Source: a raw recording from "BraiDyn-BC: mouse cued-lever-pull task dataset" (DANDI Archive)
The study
The collection pairs cortex-wide calcium imaging with behaviour in 25 mice trained over 15 sessions to pull a lever for water after a tone, to ask how cortical activity relates to movement and learning. The mice were also imaged at rest and, after training, under anaesthesia during sensory stimulation.

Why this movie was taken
It is one excerpt of a sensory session, not chosen for what it shows. Male mouse VG1-GC#63 (VGluT1-Cre::Ai162, 198 days old) is head-fixed and anaesthetised. GCaMP6s in excitatory neurons reports population calcium, not single cells, through the intact skull. Left panel: blue-excited fluorescence, fixed contrast. Right panel: blue dF/F minus violet dF/F, which reduces blood-flow signals (some remain on vessels), relative to each pixel's 25th percentile in this clip; black -4.9%, white +28.1%. Olfactory bulbs are at top, visual cortex at bottom, left hemisphere on the left, though the picture may be rotated or mirrored. Clip 0 to 59.4 s, 199 frames, each averaging 9 raw frames (about 0.3 s), so faster changes are blurred. Scale not recorded. Stimuli: white noise 3.9-4.9 and 45.1-46.1 s; right whisker pad 14.5-15.5 and 53.1-54.1 s; flashing light to left eye 34.3-35.3 s. No behaviour video.

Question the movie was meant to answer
Does cortical activity change around each stimulus, where and when, and what occurs between stimuli?

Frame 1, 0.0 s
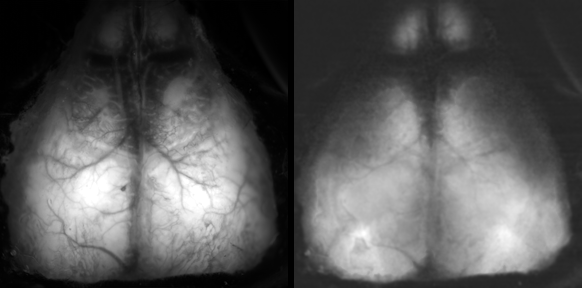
The excitatory neurons across both dorsal cortical hemispheres, and in the olfactory bulbs in front of them, carry GCaMP6s, so each patch of signal sums calcium entry from many firing cells and their processes. Sensory input reaches this sheet through the thalamus and mostly crosses the midline: the right whisker pad should drive left barrel cortex, and light to the left eye mainly right visual cortex, while noise should engage the auditory areas at the lateral edges of the view. Under anaesthesia, cortical networks commonly alternate between silent down states and synchronised up states that spread as waves, and the stimuli must compete with that rhythm.

No stimulus has been given yet in this clip, but the cortex is already active. Corrected calcium is above its low reference level over both hemispheres, highest in posterior, probably visual, cortex (about 22%), nearly as high in parietal cortex and along medial frontal cortex (about 17%), and much weaker in lateral frontal cortex (about 6%). The rough left-right symmetry suggests a spontaneous up state coordinated through callosal or shared thalamic connections. The olfactory bulbs are also raised, perhaps from breathing-driven input. Raw fluorescence largely reflects indicator expression and optics, so the bright parietal cortex there need not be the most active; vessel-shaped detail is probably residual blood signal.

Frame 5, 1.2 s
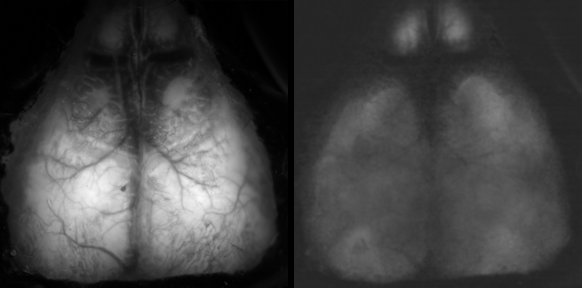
The spontaneous up state is ending across posterior and medial cortex. Excitatory neurons there hold their calcium near its peak until about 0.3 s, then the signal falls steeply in both hemispheres together, from about 22% to about 8% in posterior cortex by 1.2 s. Firing has probably stopped nearly synchronously, through potassium currents, synaptic depression or loss of thalamic drive. GCaMP6s decays over hundreds of milliseconds, so the silence likely began before the signal finished falling, and the posterior remnants may be leftover calcium.

Frontolateral cortex does the opposite: only weakly active at the start, it climbs from about 6% to 9% and becomes the most active cortical region by 1.2 s, as a band probably covering motor and adjoining somatosensory areas, stronger on the right. Because it rises while everything else falls, this is continued or new firing and not slow clearance. It could be the same wave arriving late or a new up state starting there; the frames cannot separate these.

The olfactory bulbs stay raised while cortex falls, so their activity is at least partly independent of this cortical cycle. No stimulus has been given yet in this clip.

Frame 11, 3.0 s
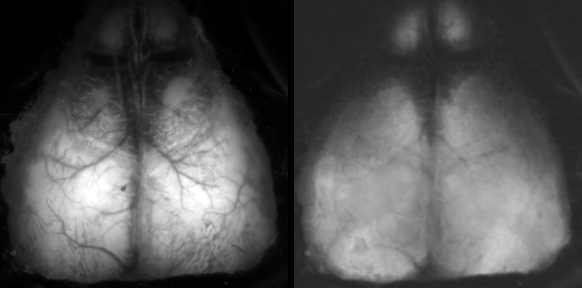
A new spontaneous up state recruits most of the dorsal cortex, still before any stimulus. Excitatory neurons in posterior, probably visual, cortex of both hemispheres lead: their calcium rises by 1.5 s while parietal cortex is still quiet. By 1.8 s medial cortex along the midline has joined, and by 2.1-2.4 s activity fills the parietal and medial frontal areas, then keeps building to 3.0 s. This order suggests a back-to-front wave, probably carried by recurrent excitation and long-range corticocortical fibres, with callosal or thalamic links keeping the hemispheres together. Slow GCaMP6s summation probably contributes to the continued climb.

The frontolateral band fades by 1.8 s and stays comparatively weak, so it did not simply expand into this wave. The posterior patches at 1.2 s, earlier read as possible leftover calcium, may instead have been this wave's beginning.

The olfactory bulbs change little, again following their own drive. The coming noise will therefore arrive on an already active cortex.

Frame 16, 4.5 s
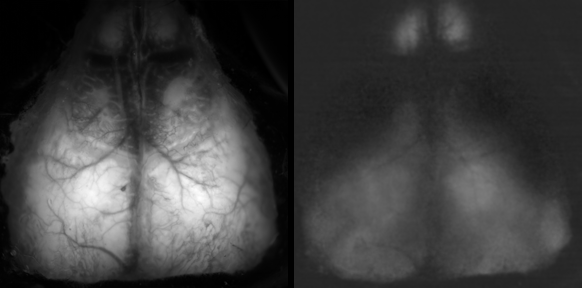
The up state peaks at about 3.3 s, strongest in right posterior, probably visual, cortex, and then collapses across both hemispheres. Excitatory calcium is already falling at 3.6 s, before the noise begins at 3.9 s, so the noise did not start this decline. Frontal cortex empties first and posterior cortex keeps more signal, so the down state appears to spread front to back, although slow GCaMP6s decay and the higher posterior peak could exaggerate that order.

During the noise, two regions on the right resist the fall. A patch at the posterolateral edge stands out by 4.2 s and persists at 4.5 s, about where auditory cortex should lie, so this may be a sound response. A right parietal patch, probably trunk or nearby somatosensory association cortex, also stops falling at 4.2 s and holds near 10%, with a weaker left partner by 4.5 s. That site is not expected to be a primary auditory target, so a spontaneous event is plausible, although noise in another recording of this mouse was followed by a similar pair of right-sided patches. The left edge shows at most a very faint counterpart, but less of the lateral cortex is visible on that side.

The olfactory bulbs remain active throughout the cortical collapse.

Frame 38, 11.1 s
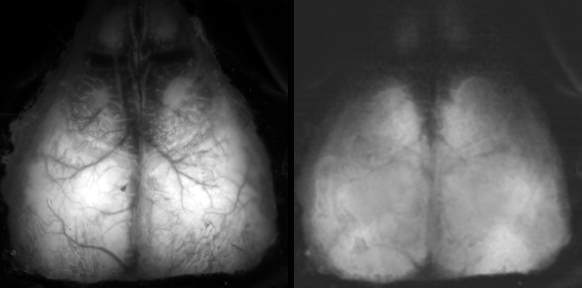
The cortex completes one up-down cycle and enters another. The first starts while the noise is still on: by 4.8 s paired parietal patches, stronger on the right, regain calcium while frontal and visual areas are still low, then nearly all areas rise together to a peak at about 5.4 s, highest in posterior, probably visual, cortex. The sound may have helped trigger this up state, but it does not grow from the auditory edge, and a similar wave returns after 9 s without a stimulus.

From 5.7 s most cortex falls while the frontolateral bands remain active, and on the right they strengthen until 6.9 s. A rise against a general fall, as at 1.2 s, means late firing there and not slow clearance. A deep down state follows, widespread at 7.8 s and lowest at 9.0 s, probably as potassium currents and lost recurrent drive keep neurons silent.

The next up state begins at 9.3 s in medial frontal cortex, and by 9.6 s includes frontal and lateral areas on both sides while posterior and central parietal areas lag. Thus waves do not always start posteriorly. By 11.1 s activity is strong almost everywhere except frontolaterally.

The olfactory bulbs decline steadily from about 5% near 6 s to 2% by 8.7 s and stay weak as cortex recovers, again dissociated from it.

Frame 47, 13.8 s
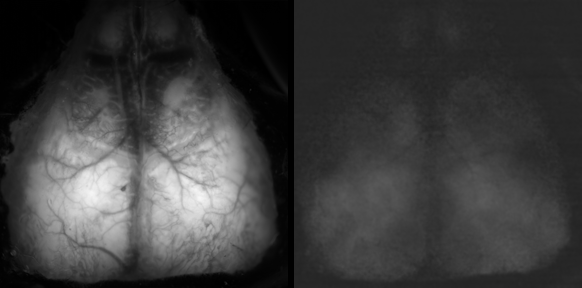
The cortex sustains its up state, then falls into a down state just before the whisker stimulus, with no stimulus to account for either. Excitatory neurons do not fade from 11.1 s: after a slight posterior dip at 11.4 s, calcium climbs to about 27% in right posterior, probably visual, cortex at 12.0 s, while parietal cortex rises steadily to about 21% and medial frontal cortex stays on a plateau. This suggests renewed recurrent firing in posterior areas within the same up state.

By 12.6 s posterior cortex is declining while parietal patches in both hemispheres hold, so activity probably shifts forward before failing. Frontolateral cortex, weakest at 12.0 s, gains calcium until 12.9 s as posterior and medial areas fall, another late frontolateral phase, but a small one that does not outlast the rest. From 12.9 s both hemispheres fall together, a pace compatible with GCaMP6s decay after firing has largely stopped; by 13.8 s only weak parietal and posterior signal remains.

The olfactory bulbs stay weak. The whisker input should meet a much quieter cortex than the noise did.

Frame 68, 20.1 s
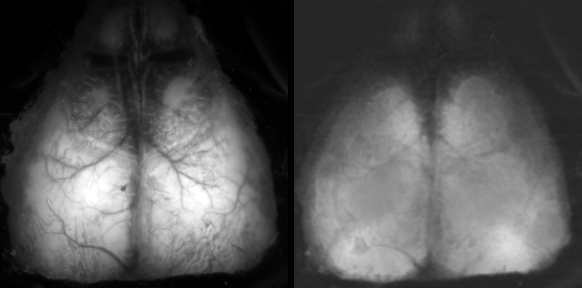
The whisker stimulus probably triggers a brief up state. Cortex is still falling, to within about 1% of reference, at 14.4 s; excitatory neurons in both hemispheres then regain calcium at 14.7 s, just after the 14.5 s onset, first along medial frontal cortex and in lateral areas, and peak at 15.3 s. In this dataset's anaesthetised recordings, including this mouse, cortical calcium rose within about 0.6 s of every right-whisker stimulus examined, and in other work a paw stimulus in slow-wave state evoked a cortex-wide wave about 90% of the time (PMC9722264). A left lateral patch, about where whisker somatosensory cortex should lie, stands out from 15.3 to 16.2 s, but the whole left lateral area already held slightly more calcium than the right before the stimulus, so timing is better evidence than side.

The wave is short and cortex then sinks below reference by 16.8 s, lowest near 18.0 s, suggesting prolonged network silence, although residual blood signal may deepen the dip. The frontolateral bands rise first from this trough, from 18.3 s and clearly by 18.6 s while parietal and posterior cortex are still silent. Medial frontal cortex joins by 18.9 s and parietal and posterior cortex by 19.2 s, a front-to-back wave that peaks posteriorly at 20.1 s.

The olfactory bulbs brighten by about 2% from 14.7 to 15.9 s, starting with the stimulus, perhaps through altered breathing or airflow.

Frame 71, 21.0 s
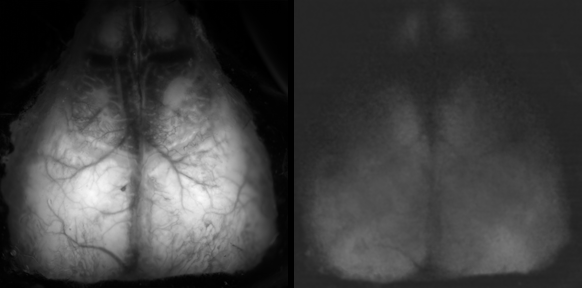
The up state ends in both hemispheres almost together, with no stimulus to account for it. Excitatory neurons hold most of their calcium until 20.4 s, then lose it steeply through 20.7 and 21.0 s, so population firing probably stopped, or nearly stopped, within a few hundred milliseconds around 20.4 s. A network-wide failure of recurrent drive, shared through callosal or thalamic links, would explain this better than a slowly travelling edge.

What remains at 21.0 s largely repeats the pattern of the peak: posterior, probably visual, cortex keeps the most and medial frontal cortex a fainter trace, while lateral frontal cortex is nearly empty. Much of this is probably leftover calcium clearing from the most active sites, so it is weak evidence for a front-to-back shutdown. No frontolateral band outlasts the rest.

The olfactory bulbs change by only about 0.2% as cortex falls, far less than their 2% rise around the whisker stimulus. That gives no support for a bulb rhythm opposed to the cortical one.

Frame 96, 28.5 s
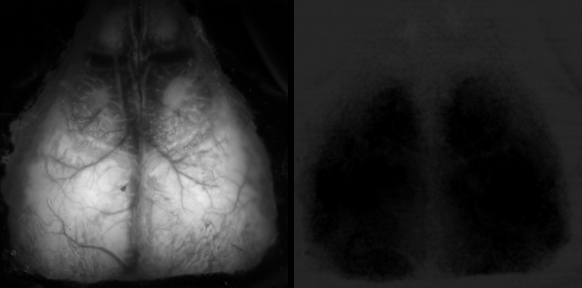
The cortex runs through two surges of spontaneous activity and then falls into the deepest down state seen so far, with no stimulus given. The silence at 22.2 s is uneven, with frontal and lateral cortex below reference and posterior cortex closer to it. Recovery begins centrally, near the midline and in parietal cortex, at 22.8-23.1 s, and excitatory neurons are active across both hemispheres by 23.4 s, peaking at about 24.0 s. At 24.6 s the signal is weaker, but paired parietal patches and right posterior cortex stand out, much as at 12.6 s, so parietal areas probably often fire late in an up state.

At 25.2 s nearly all cortex is back within about 1% of reference. A second, smaller surge then rises almost everywhere at once, slightly more in posterior cortex, and peaks at 25.8 s. From 26.1 s the frontolateral bands hold their calcium as the rest empties, and they outlast it to 27.0-27.3 s, slightly stronger on the right, a recurring but not obligatory ending. The widespread trough at 28.5 s probably reflects near-silent firing after calcium clears, perhaps deepened by delayed blood signal.

The olfactory bulbs rise by about 2% to 26.1 s with cortex active and fade by 28.5 s with it silent, so they can change without a stimulus and without opposing cortex.

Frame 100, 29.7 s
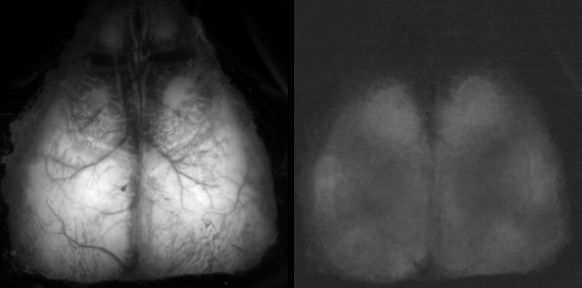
The cortex leaves its deep down state through several separate sites rather than one advancing front, and no stimulus is being given. Both hemispheres stay silent through 28.8 s. By 29.1 s excitatory neurons in frontal and left lateral cortex begin to recover, while right parietal cortex remains deeply depressed. At 29.4 s paired frontal patches, probably motor cortex, and lateral patches, probably somatosensory and stronger on the left, rise above reference while posterior cortex is still below it. By 29.7 s posterior cortex has joined and central parietal areas lag.

Near-simultaneous frontal and lateral onset suggests that linked sensorimotor areas, or shared thalamic input, ignite together before recurrent excitation recruits the rest; 0.3 s averaging could hide a fast wave between them.

The left lateral site coincides with the patch seen after whisker stimulation at 15.9 s, so left-biased activity there can arise spontaneously. The patch alone therefore does not identify a whisker response; the tight timing of that earlier wave is the stronger evidence. The olfactory bulbs stay weak.

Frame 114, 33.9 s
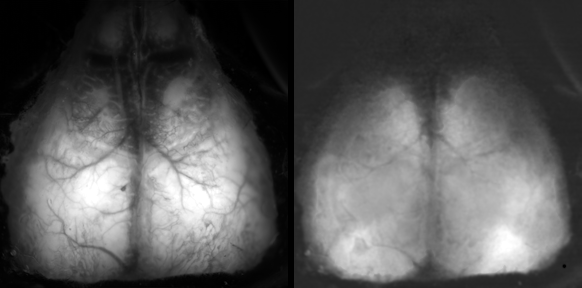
The cortex completes one up-down cycle and reaches another strong up state just before the light stimulus. Excitatory neurons are active across both hemispheres at 30.3 s. By 31.2 s calcium has dropped, with parietal areas keeping most of what remains, and by 31.8-32.1 s the cortex is nearly silent.

At 32.4 s the frontolateral bands rise from that trough on both sides, slightly stronger on the right, while posterior cortex sinks further. This is fresh firing after local silence, the same front-first start seen at 18.6 s, so the bands can begin an up state as well as end one. They probably recruit the rest through long-range excitation, though shared thalamic drive could do the same. By 33.3 s activity is widespread, and by 33.9 s right posterior, probably visual, cortex peaks strongly, with a weaker left counterpart.

That peak precedes the flash at 34.3 s, so it is spontaneous, and right-biased visual activity afterward will not by itself prove a left-eye response. The visual areas may also be partly depressed or refractory when light arrives. The olfactory bulbs stay weak throughout.

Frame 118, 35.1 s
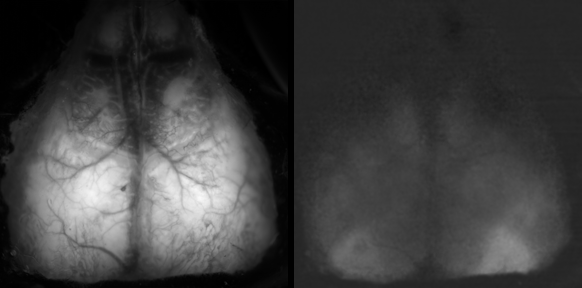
The up state collapses as the light comes on, but right visual cortex gives way more slowly than the left, probably a small left-eye response. Excitatory neurons in most of the cortex hold their calcium to 34.2 s, though right visual cortex is already slipping from its peak. From 34.5 s both hemispheres drop together, leaving frontal cortex nearly empty by 35.1 s. The pace resembles the unstimulated collapse after 20.4 s, so ordinary network failure is sufficient. In other work a sensory volley can end an up state, so the flash could have hastened this one, but one trial cannot show that.

Left and right posterior, probably visual, cortex stand almost level at 34.2 s (21% and 22%). Between 34.5 and 34.8 s the left keeps 69% of its calcium and the right 87%, and by 35.1 s the right holds 11% against 7%. Leftover calcium from a higher start does not explain this, because the right had lost that lead before the flash; no collapse step earlier in the clip was so lopsided. Crossed input sustaining some right-sided firing fits, and in another recording of this mouse right visual cortex briefly rose while the rest fell after a left-eye flash. It remains one trial here, and the two sides have differed spontaneously. The olfactory bulbs stay weak.

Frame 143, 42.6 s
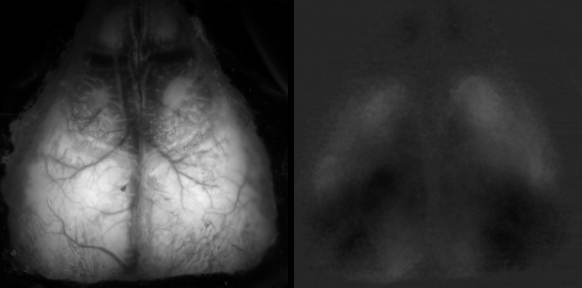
The cortex mounts another strong up state just after the light, then empties into a deep trough and begins to recover. Visual calcium falls to its minimum at 35.4 s; at 35.7 s excitatory neurons in posterior, probably visual, cortex of both hemispheres fire again as a band across the back of the brain, while frontal and parietal cortex are still sinking. By 36.3 s activity is widespread. This posterior start, 0.4 s after the light ended, differs from the frontolateral start before 33.9 s, so a delayed or rebound light response is possible, though an unstimulated wave also began posteriorly at 1.5 s.

By 37.5 s parietal and medial frontal areas have filled in. Left visual cortex then declines while the right stays near 20% until 37.8-38.1 s, an unusually large difference that may reflect lasting left-eye drive or spontaneous asymmetry. By 39.0 s most cortex has fallen, while frontolateral bands strengthen on both sides, peaking at 39.3 s. Because they rise as the rest falls, this is late firing, not slow clearance.

After near-silence at 41.4 s, a small right parietal patch recovers first, at 41.7-42.0 s, without a left partner. The frontolateral bands follow by 42.3-42.6 s, with weak posteromedial recovery while lateral parietal cortex stays depressed. Frontolateral circuits thus appear at both ends of the cycle, perhaps because they are more excitable or separately driven. The olfactory bulbs stay weak.

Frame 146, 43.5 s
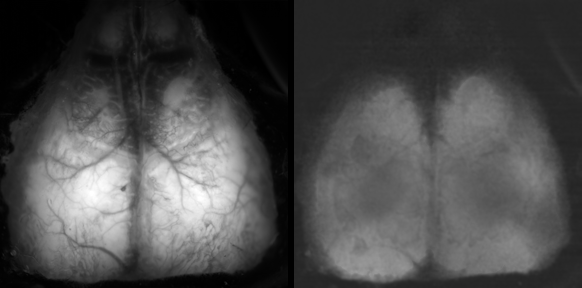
The cortex turns the frontolateral activity into a full up state across both hemispheres, with no stimulus present. Excitatory neurons in the frontolateral bands, probably motor and adjoining somatosensory cortex, strengthen by 42.9 s, more on the right, as posteromedial cortex also gains calcium, earlier on the left. By 43.2 s medial and posterior areas are filling in while lateral parietal cortex, especially on the right, still lags. The largest, most widespread rise comes by 43.5 s, leaving both central parietal regions as weaker islands between active frontal, lateral and posterior cortex.

Activity therefore closes in on parietal cortex from both ends rather than sweeping one way. Early sites probably recruit the rest through long-range excitation once enough neurons fire together, though shared thalamic drive could do the same. The small right parietal patch that recovered first at 41.7 s did not grow directly into this wave; the bands did, which supports them as its main initiating site. Left posterior cortex slightly leads the right, so the right visual bias is not fixed. The olfactory bulbs stay weak.

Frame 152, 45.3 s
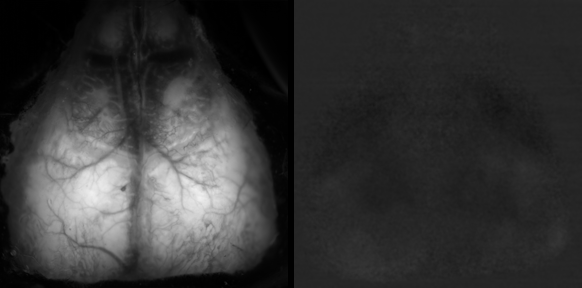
The up state peaks at about 43.8 s and then fails across both hemispheres before the noise begins at 45.1 s, so the sound did not cause the collapse. Excitatory neurons in the lagging parietal areas partly catch up at the peak, while posterior, probably visual, cortex is strongest, especially on the left. Calcium then falls from 44.1 s in both hemispheres. Right lateral, probably somatosensory, cortex keeps a faint patch to 45.0 s, which could be late firing or slow clearance. By 45.3 s frontolateral cortex lies below reference, so the bands do not prolong this cycle.

Against that near-silence, a small, weak patch stands out at the right posterolateral edge at 45.3 s, just after noise onset. It lies near the patch seen during the first noise, about where auditory cortex should be. This repeat modestly strengthens the sound-response reading, but one faint frame and no clear left counterpart leave residual or spontaneous activity possible. The olfactory bulbs stay weak.

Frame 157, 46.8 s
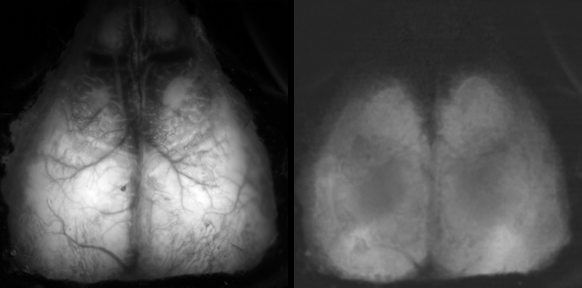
The cortex leaves its down state late in the noise and builds an up state across both hemispheres. At 45.6 s, as frontal cortex sinks further, excitatory neurons in the right posterolateral patch hold their calcium near 1%. Residual calcium should have faded, so this is probably local firing, strengthening the sound-response reading. The patch stands out less by 45.9 s with noise still on, as an adapting onset response might. A left counterpart is barely detectable, perhaps because less of the left lateral cortex is in view.

The wave does not simply spread from there. At 45.9 s a right lateral, probably somatosensory, patch and paired posteromedial patches appear; by 46.2 s frontal, left lateral and posterior areas have joined. Central parietal cortex lags and is still a weaker island on both sides at 46.8 s, when posterior, probably visual, cortex is strongest. Noise may have hastened this ignition, since an up state also followed the first noise, but similar multi-site starts occurred without stimuli, and noise was not consistently followed by a wave in other anaesthetised recordings of this dataset. The olfactory bulbs stay weak.

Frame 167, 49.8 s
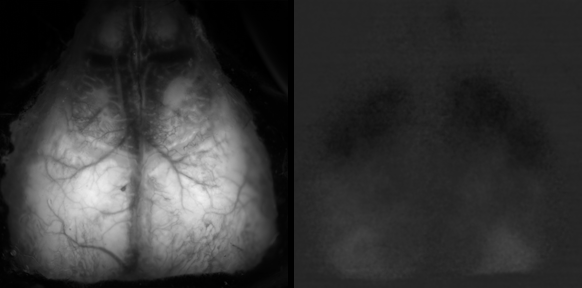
The up state peaks at about 48.0 s, then shuts down from front to back. Frontolateral excitatory neurons are already losing calcium at 47.4 s, while posterior, probably visual, cortex is still climbing in both hemispheres to about 27%, almost equal on the two sides. Opposite changes at the same time cannot come from slow GCaMP6s clearance alone, so this is better evidence for a travelling shutdown than the earlier collapses. Frontolateral circuits probably tire or are inhibited first, while recurrent drive continues behind them.

Central parietal cortex fills last, between 47.1 and 48.0 s. It keeps about 90% of its peak at 48.3 s as posterior cortex declines somewhat faster, again late in the cycle. Firing then probably fails broadly, leaving faint posterior remnants by 49.8 s and frontolateral cortex below reference, perhaps deepened by residual blood signal.

The peak comes 1.9 s after the noise ended and outside auditory cortex, so it is not a direct sound response. The olfactory bulbs stay weak.

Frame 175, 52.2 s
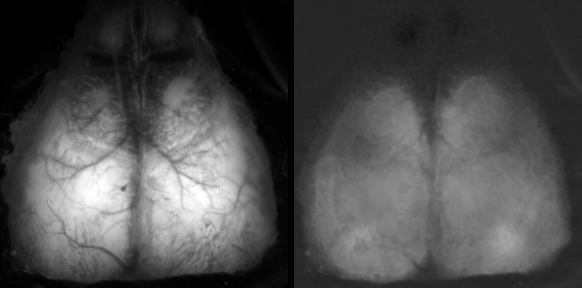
The cortex sinks into a down state and then ignites from parietal cortex, with no stimulus given. Excitatory neurons in both hemispheres lose their remaining posterior calcium by 50.7 s and are quietest at 51.0 s, frontal and right lateral cortex lying furthest below reference. A faint right parietal patch at 50.1 s fades without recruiting its neighbours, perhaps a local burst too weak to restart the network.

At 51.3 s paired parietal patches rise, stronger on the left, while everything around them is still silent. By 51.6 s medial and posterior areas have joined, by 51.9 s activity fills both hemispheres, and by 52.2 s it is stronger still, peaking in right posterior, probably visual, cortex, with the frontolateral areas lagging. The paired onset suggests callosal or shared thalamic drive, followed by fast long-range recruitment. A parietal start also occurred during the first noise, at 4.8 s; this one shows that it needs no stimulus. Parietal cortex is therefore not inherently late, as several cycles had suggested; the initiating site varies.

The olfactory bulbs lie about 1% below reference from 50.7 s and stay there as cortex recovers.

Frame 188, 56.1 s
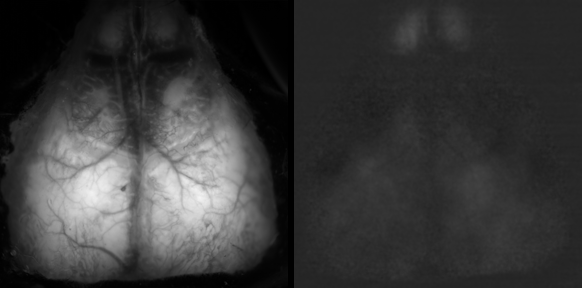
The cortex shifts from a posterior to a frontal phase, then surges again with the whisker stimulus before falling silent. By 52.8 s, before the stimulus starts at 53.1 s, excitatory neurons in posterior, probably visual, cortex are losing calcium while paired parietal patches and right frontal cortex stand out. By 53.4 s the frontolateral bands dominate, slightly stronger on the right. They began strengthening before the stimulus and lack the left bias expected from right-whisker input, so they are probably spontaneous.

Most other cortex is still falling at 53.1 s and turns upward by 53.4 s, fastest in left lateral cortex, where the rise also peaked after right-whisker stimulation in another recording of this mouse. That site is probably barrel or neighbouring secondary somatosensory cortex, which receive whisker input almost together (PMC6972923). Activity refills both hemispheres by 54.0 s. This repeats the immediate restart at 14.7 s, so crossed whisker input probably triggered the surge, although the right side joins almost equally and unstimulated double surges occurred earlier. Frontolateral cortex falls first, from 54.0 s, while the rest peaks at 54.3-54.6 s; right parietal cortex holds longest, and nearly everything is silent by 56.1 s.

The olfactory bulbs turn upward at 53.7-54.0 s and keep rising, again soon after a whisker stimulus. The same happened in the dataset's other anaesthetised recordings examined, so the stimulus probably drives them, perhaps through airflow or altered breathing.

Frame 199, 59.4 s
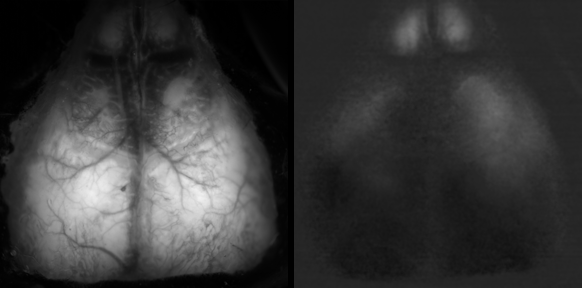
The cortex runs one more spontaneous up-down cycle, with the last stimulus over since 54.1 s. At 56.7 s excitatory neurons in posterior, probably visual, and medial cortex are active in both hemispheres while frontolateral cortex stays below reference. By 57.3 s activity fills nearly everything, so this wave runs roughly back to front, like the one before 3.0 s.

Posterior calcium is falling by 57.6 s. Paired parietal patches, stronger on the left, hold theirs as their surroundings empty by 58.2 s, probably by continued local firing. By 58.8 s only traces remain. The frontolateral bands then rise again by 59.1-59.4 s, stronger on the right, while posterior cortex drops below reference. This is fresh firing, but the clip ends before showing whether it ignites another wave.

The olfactory bulbs reach about 6% by 57.9 s and stay raised through the cortical collapse, again pointing to separate drive. Across the clip, spontaneous waves dominate. The most repeatable stimulus effects are the prompt up-state restart and olfactory bulb rise at both whisker stimuli; a faint right auditory-edge response to noise and a right-biased visual signal after light are weaker.

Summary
Excitatory neurons across both hemispheres alternate between widespread up states and near-silent down states, about fifteen times in the minute. Recurrent excitation, callosal fibres and thalamic input probably ignite and coordinate these waves, while potassium currents and synaptic depression probably help end them; GCaMP6s shows only the resulting calcium. Large up states peak near 3.3, 12.0, 20.1, 33.9, 37.5, 43.8, 48.0 and 54.6 s, with smaller ones between, often strongest in posterior, probably visual, cortex and often more on the right. Deep troughs include 9.0, 18.0 and 28.5 s.

The route varies. Activity begins posteriorly at 1.5 and 35.7 s, in medial frontal cortex at 9.3 s, frontolaterally at 18.6 and 32.4 s, and in paired parietal patches at 4.8 and 51.3 s. In other work anaesthetised mouse cortex also shows waves in both directions between sensorimotor and visual areas (PMC5401891). Shutdown is nearly synchronous at 20.4-21.0 s but runs front to back from 47.4 s. The olfactory bulbs are active early, mostly weak from about 9 to 54 s, and strongly active at 59.4 s, partly independently of cortex.

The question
The movie answers this partly. Between stimuli, cortex clearly generates large bilateral waves (33.9 s, before the light). Whisker stimuli have the clearest effect: cortex stops falling and a bilateral wave starts within about 0.3 s both times (14.7 and 53.4 s), and olfactory bulb signal rises. Cortex also rose after all six right-whisker stimuli in three other anaesthetised recordings from the dataset, one from this mouse, so this is probably a triggered up state; left bias is small. Noise leaves a weak patch near right auditory cortex at 4.2-4.5 s and 45.3-45.6 s, with at most a very faint left counterpart. Light coincides with a collapse in which right visual cortex falls more slowly than left from a nearly equal start (34.2-35.1 s), and a wave then starts in visual cortex at 35.7 s; a left-eye response is plausible but rests on one trial.

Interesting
Frontolateral bands, often stronger on the right, are active both late in up states (6.9, 39.3 s) and from near-silence (18.6, 32.4, 42.6 s). Their circuits may be more excitable or separately driven. The pattern is clear; the cause is uncertain. Electrode recordings there and in thalamus, with local optogenetic silencing, would test whether they initiate waves.

Paired parietal patches sometimes outlast neighbouring activity (12.6, 58.2 s) yet start waves at 4.8 and 51.3 s. This suggests the initiating site shifts, perhaps with local recovery from the previous wave. I am moderately confident. Faster imaging over many cycles could relate onset site to preceding activity; callosal silencing could test the pairing.

Olfactory bulb activity drifts over tens of seconds, can stay high while cortex empties (1.2, 59.4 s), and rises after each whisker stimulus (14.7-15.9 s, from 53.7 s). Breathing, stimulus airflow or anaesthetic depth might drive it. The dissociation and the stimulus timing are fairly secure, the cause a guess; respiration recording and naris occlusion would test it.

